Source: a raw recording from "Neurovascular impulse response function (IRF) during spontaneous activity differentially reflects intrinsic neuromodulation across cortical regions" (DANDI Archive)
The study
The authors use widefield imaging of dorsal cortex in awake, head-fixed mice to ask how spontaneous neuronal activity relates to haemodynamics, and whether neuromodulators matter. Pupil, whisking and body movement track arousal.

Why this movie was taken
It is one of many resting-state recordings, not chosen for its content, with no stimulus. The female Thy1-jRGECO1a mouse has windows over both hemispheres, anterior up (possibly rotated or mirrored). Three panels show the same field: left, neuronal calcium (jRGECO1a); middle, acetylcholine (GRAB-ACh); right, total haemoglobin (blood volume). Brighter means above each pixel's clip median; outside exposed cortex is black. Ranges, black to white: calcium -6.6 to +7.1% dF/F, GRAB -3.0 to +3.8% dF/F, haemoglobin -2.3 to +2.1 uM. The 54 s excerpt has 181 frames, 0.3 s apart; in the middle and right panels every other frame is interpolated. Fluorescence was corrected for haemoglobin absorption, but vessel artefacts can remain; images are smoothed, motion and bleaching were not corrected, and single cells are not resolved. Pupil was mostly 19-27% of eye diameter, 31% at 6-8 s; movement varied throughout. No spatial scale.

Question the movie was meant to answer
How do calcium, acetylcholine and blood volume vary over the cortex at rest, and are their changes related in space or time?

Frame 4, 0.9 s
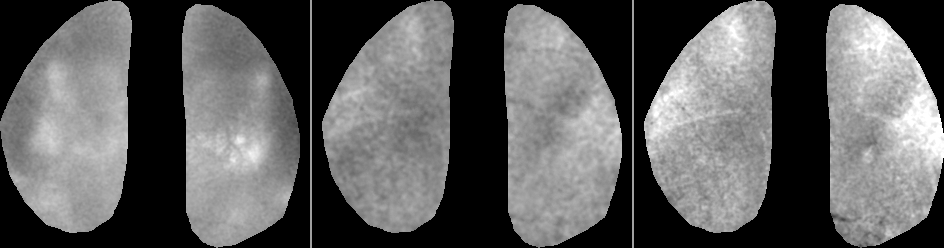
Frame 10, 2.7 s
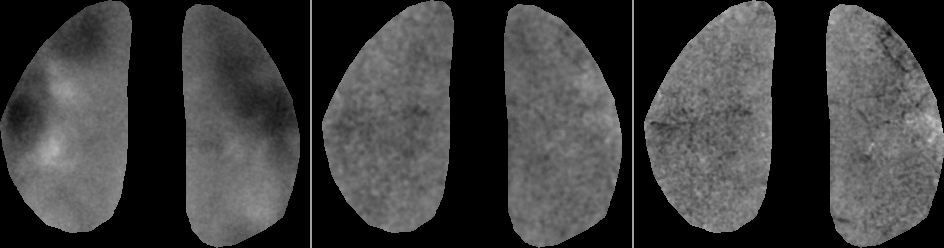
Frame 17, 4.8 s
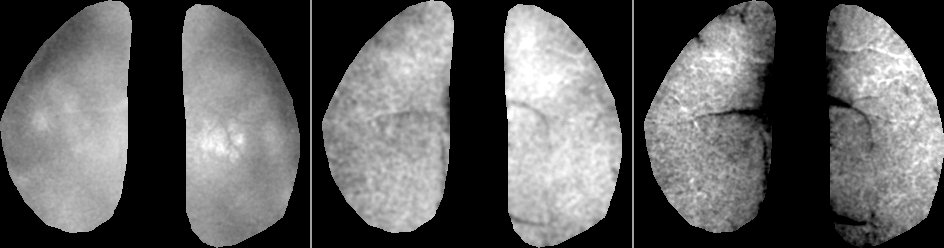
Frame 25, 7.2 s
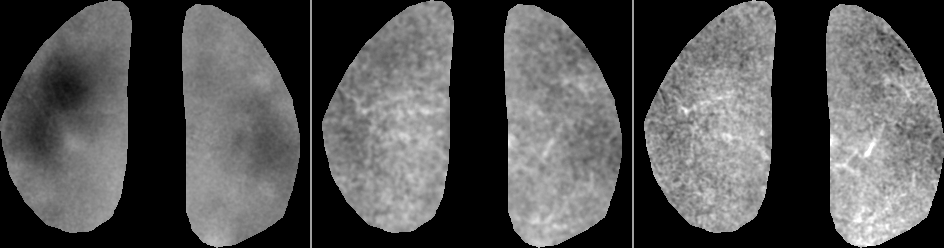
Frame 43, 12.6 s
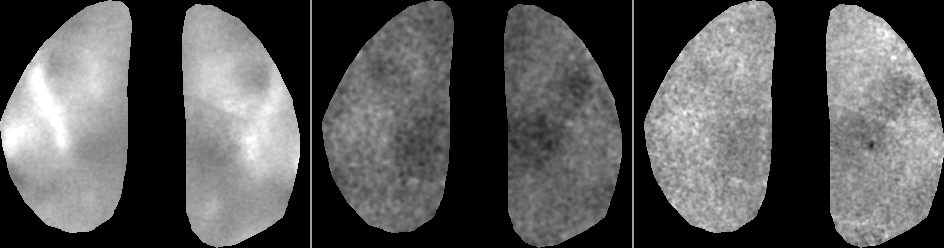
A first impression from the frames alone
A fixed, punctate cortical node fires repeatedly in very different network states. Seen: a compact, roughly round calcium spot returns at nearly the same place at 0.9, 13.2, 15.0, 18.3, 21.6, 29.1, 33.6, 41.4, 44.7 and 46.2 s. It is also the core of the larger anterolateral bursts at 22.5, 23.1 and 32.4 s. It is the island still active in the 15.0 s silence, and it also appears when acetylcholine is high (21.6, 33.6, 44.7 s). At 30.6 s a small low sits about there, so it can pause focally too. The positions may form two neighbouring sites, one slightly anterior (15.0, 22.5, 23.1, 41.4 s) and one slightly posterior (21.6, 29.1, 33.6, 44.7 s). A paired spot opposite is visible at 0.9, 33.6 and 45.6 s. The notes treat these as unrelated islands and spots. Inference: this could be a discrete body-part module (forelimb, orofacial or premotor) with its own input, and perhaps an initiation site for larger anterolateral bursts.

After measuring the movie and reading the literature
A fixed body-map spot lights up at rest
A roughly half-millimetre patch at the front-side of the mouse cortex flashes again and again in the same place at rest, and because it has a matching partner on the other side and counterparts in other mice, it is most likely an ordinary piece of the body map, although that identity was not tested.

What could not be tested comes first: no atlas, stimulation map, limb or face video, or raw baseline image is available, so the body part and cause are inference.

The spot is real. In calcium a compact anterolateral patch near (53,69) brightens repeatedly, with a band-passed peak in 61 of 181 frames and in 12 of 13 frames the reader named. Against frame-shifted surrogates, its position is more fixed than chance on the left in 4 of 4 bilateral movies and on the right in 3 of 4. It is not unique: 12 discs in main pass the same test. The two sides rise together at zero lag in 4 of 4 movies, from three mice (r 0.58-0.78), and right-side discs far from the partner never exceed 0.37. Choosing frames on the right node recovers the left spot within 6 px in all four, so the shape is not made by selecting on itself. A one-hemisphere mouse shows a similar spot; another was unreadable.

Several of the reader's details change. The 'active island' at 15.0 s is below its own median, its surroundings merely lower and near the display floor. The spot shares most of its variance with its field (r 0.89). It does not lead anterolateral bursts at 0.3 s in any of four movies. It occurs in every global-activity quartile in main, but a neighbouring seed in the mouse's other session is strongly state-linked.

The two-site idea is open. Clustering of main barely prefers two sites to one, correlation falls smoothly, and one 'posterior' event is anterior; yet three other movies prefer two clusters. In both sessions of this mouse the posterior flank follows whisking (r 0.54, 0.83) and the anterior does not (0.08, 0.20). The other two mice do not clearly show this, and the p value is at the floor of a short test.

Smoothing and median subtraction cannot produce a paired recurring patch; every-third-frame sampling hides faster order, and gain contributes part of the amplitude.

The best reading is a homotopic map module, about half a millimetre if the lab's 20 um pixel applies, probably forepaw or adjoining mouth. This is known: in the same transgenic line PMC10592480 derives symmetric, reproducible rest parcels that delineate forepaw and mouth, and PMC11116703 finds localised somatosensory components across sessions. Nothing firmly new remains. The source paper could not be found openly; only its record was read.

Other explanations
1) Local expression or gain hotspot: part of the signal (slope 1.18 in main, 1.28 in rec_16137757; contrast-ring r 0.29 and 0.49). Against it as the whole: residual after gain removal is still the field's largest in main, a far-side partner shares it, and it recurs in 3 bilateral mice. The baseline image was not available. About 7%.
2) Brain-motion or vessel artefact: mean event is one-signed (2.12 at the node, deepest surround -0.57), and contrast does not follow the accelerometer significantly in 4 of 4. But displacement was not measured, and the posterior flank does follow movement in this mouse. About 3%.
3) Chance maxima: rejected on the left in 4 of 4 bilateral movies; right node of rec_16137757 not distinguishable (30 versus 35.5). About 1%.
4) Initiation site for larger bursts: no lead at 0.3 s in 4 of 4; faster leads untestable. About 4%, compatible with the main explanation.
5) Two adjoining sub-sites, as the reader proposed: open, about 40%, compatible with the main explanation. For: clustering in 3 of 4, and a behaviour split in 2 of 2 sessions of this mouse. Against: smooth correlation, frame 150 misassigned, split not seen clearly in the other 2 mice.

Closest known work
Nearest: PMC10592480 (opened, passages). Thy1-jRGECO1a, awake widefield; clustering of quiet-rest activity gives reproducible bilaterally symmetric parcels (92 ROIs, five mice) delineating whisker, forepaw, mouth, hindpaw and visual regions; grooming activates mouth and forepaw areas. Same: indicator, state, fixed bilateral modules across mice. Left as new: only event-level description of one node, and an unproven anterior/posterior split.
PMC11116703 (opened, passages): group ICA gives localised somatosensory components reproducible across sessions and states; anaesthesia series.
PMC5328594 (opened, passages): spontaneous motifs, with separate forelimb, mouth and nose S1 regions named; spike-triggered maps.
PMC6814845 and PMC7026117 (abstracts only): spontaneous cortical activity/sensory motifs in somatosensory cortex.

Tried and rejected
- My earlier 'two sites not shown' rested on main only; the other three movies' clustering and the flank behaviour test are now reported. The earlier 'behaviour barely tracks' omitted (57,78) in rec_16137757, where 2-s contrast versus whisking is 0.81 and movement 0.70.
- That same off-centre seed gave a lower left-right r, 0.45, versus 0.71 at (53,69).
- Spatial ICA of the patch: maps never passed the display threshold, not used.
- First GRAB/HbT comparison used wrong panel offsets; redone. Local GRAB-ACh follows contrast at r 0.48 (main), 0.55 (rec_16137757), 0.49 (rec_16137735) versus random-disc 95th percentiles 0.41, 0.45, 0.52: above in 2 of 3. Norepinephrine in rec_16137903 is below (0.30 at lag 0 versus 0.35). Interpolated frames and possible crosstalk; not claimed. Local HbT exceeds its 95th percentile in main (0.40 versus 0.35) and rec_16137757 (0.43 versus 0.35) only.
- The about -0.4 correlation with the lateral neighbour is biased by the subtraction ring; not claimed.
- Display clipping at the spot in 7 frames underestimates the largest bursts.
- Processing: median subtraction and a fixed window cannot create a moving-in-time, far-side-matched blob; 0.8-1.5 px smoothing is far below 17-26 px. The band-pass favours small blobs, so surrogates used the same filter. Taking every third 10-Hz frame can alias fast events and hides order within 0.3 s. A 54 s excerpt cannot give rates for the whole recording.

